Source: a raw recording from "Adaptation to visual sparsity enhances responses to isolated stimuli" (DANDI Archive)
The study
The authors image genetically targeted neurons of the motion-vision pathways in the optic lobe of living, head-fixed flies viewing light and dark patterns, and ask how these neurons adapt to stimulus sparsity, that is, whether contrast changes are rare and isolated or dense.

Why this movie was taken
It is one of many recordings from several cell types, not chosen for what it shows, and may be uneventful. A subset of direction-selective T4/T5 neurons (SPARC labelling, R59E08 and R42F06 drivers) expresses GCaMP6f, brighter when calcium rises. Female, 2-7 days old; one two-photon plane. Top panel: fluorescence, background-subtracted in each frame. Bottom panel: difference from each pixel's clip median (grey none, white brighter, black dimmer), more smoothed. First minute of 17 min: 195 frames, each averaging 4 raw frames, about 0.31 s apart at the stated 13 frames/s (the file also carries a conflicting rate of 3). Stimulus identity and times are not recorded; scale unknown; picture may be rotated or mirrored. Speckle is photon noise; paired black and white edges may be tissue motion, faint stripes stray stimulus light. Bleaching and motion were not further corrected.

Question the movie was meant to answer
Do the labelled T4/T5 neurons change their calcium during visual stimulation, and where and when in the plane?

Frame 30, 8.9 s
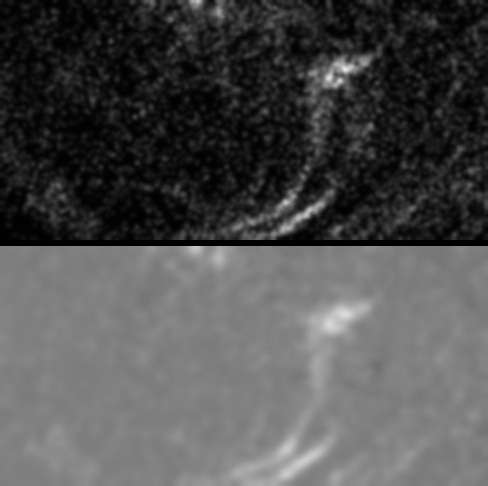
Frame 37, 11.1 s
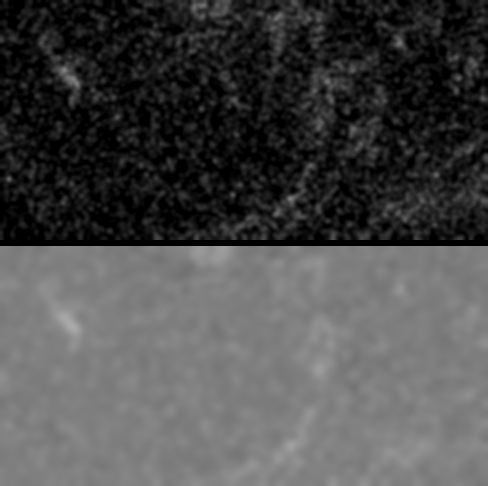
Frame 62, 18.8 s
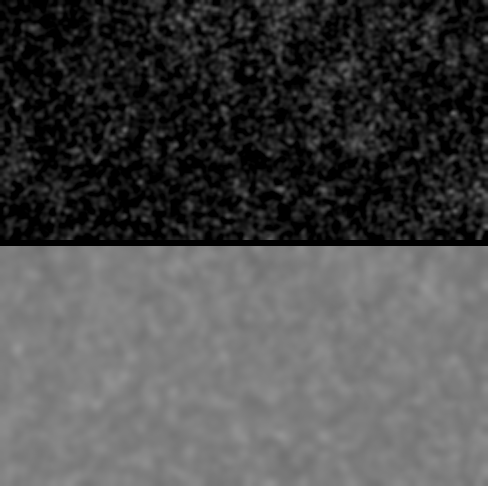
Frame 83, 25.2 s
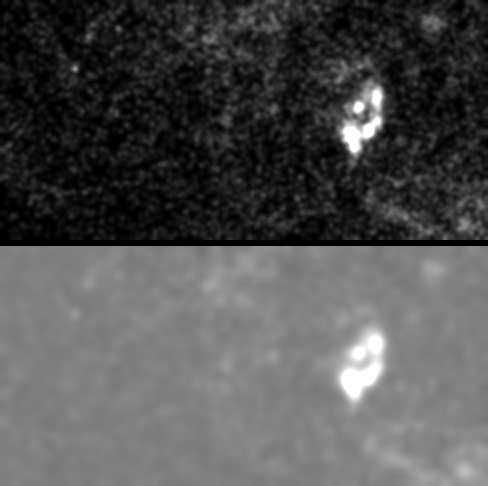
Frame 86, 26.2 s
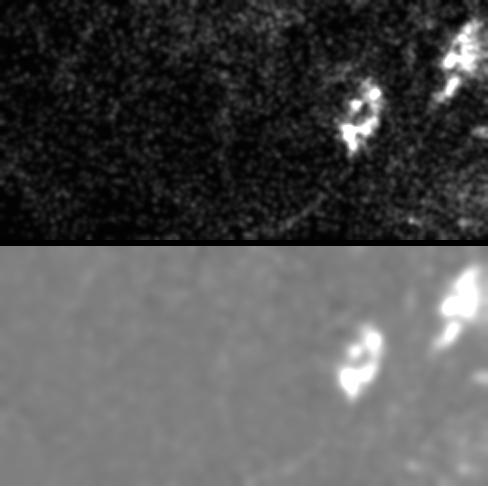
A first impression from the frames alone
Background noise seems to alternate on the same roughly 24 s cycle, and its switches coincide with arbor and loop responses. Seen: in the sampled frames the structure-free background looks smoother at about 0-9, 25-33 and 50-57 s. It looks harsher, with blacker gaps, at about 10-23, 35-47 and at 59.7 s; the difference panel is also smoother in the quiet spans. The branched arbor responds near each quiet-to-harsh change (9, 33.5, 57.5 s) and the loop near each harsh-to-quiet change (25.2, 49.2 s). Known: subtracting a frame's background removes the mean of stray light but leaves its shot noise. Inference: the noise may be a hidden record of screen luminance or stimulus epoch, replacing the missing stimulus log. The two sites would then prefer opposite transitions, as ON-driven T4 and OFF-driven T5 could, or cells with different receptive fields or directions. This is a visual impression of grain, not a measurement.

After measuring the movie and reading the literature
Background grain likely records the hidden visual stimulus
The background grain in this fly-brain movie rises and falls in slow ramps that are nearly identical in another fly, probably because display light leaks into the detector, and most detected cell responses in this movie begin during those ramps, some as the grain grows and others as it fades.

T4 and T5 neurons detect motion of bright and dark edges respectively. This recording has no stimulus log, and the first reader suspected that background grain kept a hidden record of the screen. Two tests cannot be run: there is no log or photodiode trace, and raw unsubtracted frames were not available. That the grain reports screen light is therefore inferred.

What is seen is clear. Noise variance in structure-free tissue follows a trapezoid between 41 and 148 raw units squared, with two full cycles of about 24 s and a third onset. These are slow ramps, not switches. The excess is additive, spatially uniform, and leaves structure contrast nearly unchanged, as added light would, and unlike laser, gain or motion changes. Another fly filmed from its first frame has the same trace (r 0.966 unsmoothed, zero lag), and a third continues the schedule until about 101 s: 2 of 2 other T4/T5 movies. Three Mi1 or Tm1 movies lack it. Averaging four frames and subtracting a constant cannot produce it.

The link to cells is weaker. Here 37 of 38 events begin in ramps (p 0.036), but p ranges from 0.021 to 0.087 across detection settings. In rec_16123668 it is 25 of 26 (0.036 to 0.19), and in rec_16123853 29 of 33, not significant at any setting. Events within a sweep are not independent. The arbor fires in 3 of 3 rises and the loop in 2 of 2 falls. Small threshold crossings at other times, a raised arbor signal from 39 to 44 s, and a variable loop phase count against a strict rule. Of 23 sites here, 19 followed one polarity; in rec_16123853, 9 of 24 responding sites answered both.

The likeliest stimulus is a light edge and then a dark edge crossing the screen. Sites change order between sweeps: the loop precedes the right-hand site in one fall and follows it in the next, which a uniform fade would not produce. Published T4/T5 recordings start with bright and dark edges moving in four directions (PMC13211874). Brightening- and darkening-driven sites fit T4 and T5 (PMC5582866), but cell type, direction and receptive-field position are untested.

The source paper was not found. Stray stimulus light is a known nuisance (PMC7515906; PMC9041195). What remains new is technical: a recovered slow stimulus clock for these three recordings. The biology is ordinary.

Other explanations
1. Laser-power or gain change: predicts structure scaling with noise; not seen. Below 2%.
2. Display scaling or nearby bright cells: contrast is fixed; noise stays high from 14 to 20 s with little activity; remote pixels agree. Below 1%.
3. Motion correction or interpolation changing the grain: frame shifts do not follow noise (r 0.13 and 0.07) and autocorrelation is unchanged. Below 1%.
4. Diffuse tissue fluorescence: would follow anatomy; excess is uniform. About 2%.
5. Uniform brightening and dimming rather than moving edges: same noise trace, but site order changes or reverses between sweeps. Different cells with different delays could not easily reverse. About 10%.
6. Sites differ in direction or screen position, not polarity: arbor fired strongly in 3 of 3 rises and 0 of 2 falls, loop in 2 of 2 falls and 0 of 2 full rises, but only two or three sweeps exist, and regions may hold several cells. About 25%.

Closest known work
Nearest, PMC13211874 (passages read): T4/T5 recordings always started with ON and OFF edges moving in four directions for automated cell selection. Same: the inferred stimulus and its place at the start. Differs: stimulus logged, different laboratory setup. What is left as new: only recovery of the schedule from residual noise in this dataset.
PMC5582866 (passages read): T4 respond to brightening, T5 to darkening, both direction-selective. Same: polarity split. Differs: controlled stimuli, direction measured.
PMC7515906 (passages read): stimulus light in the detection band gives an image artefact, rejected by filters. Same cause of the grain; they remove it.
PMC9041195 (passages read): stimulus crosstalk with fluorescence detection, removed by interleaving. Same mechanism.
PMC8371135 (passages read): T5 input receptive fields; background on ON and OFF responses.
No paper found that reads a stimulus from post-subtraction shot noise; the search was limited.

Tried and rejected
Laser or gain modulation, smoothing change. Clipping in the top panel (difference panel agrees). Leak from active cells. Repeated frames (minimum difference 6.53 grey levels). Motion or alignment. Noise tracking field-mean fluorescence here (r 0.07). Processing of the excerpt: averaging 4 raw frames and subtracting one constant per frame cannot create a slow variance cycle, and the same processing gave no trapezoid in 3 other movies; the one-minute excerpt does limit the count to two full cycles. Reading direction from ramp shape: no screen geometry, not claimed. Noise as a stimulus record in Mi1: follows fluorescence (r 0.78 in each). Fast frame-to-frame noise is not shared between flies (residual r 0.136), so only the slow schedule is claimed. A one-frame dip at 12 s in 668 looks like an alignment artefact and was filtered out.

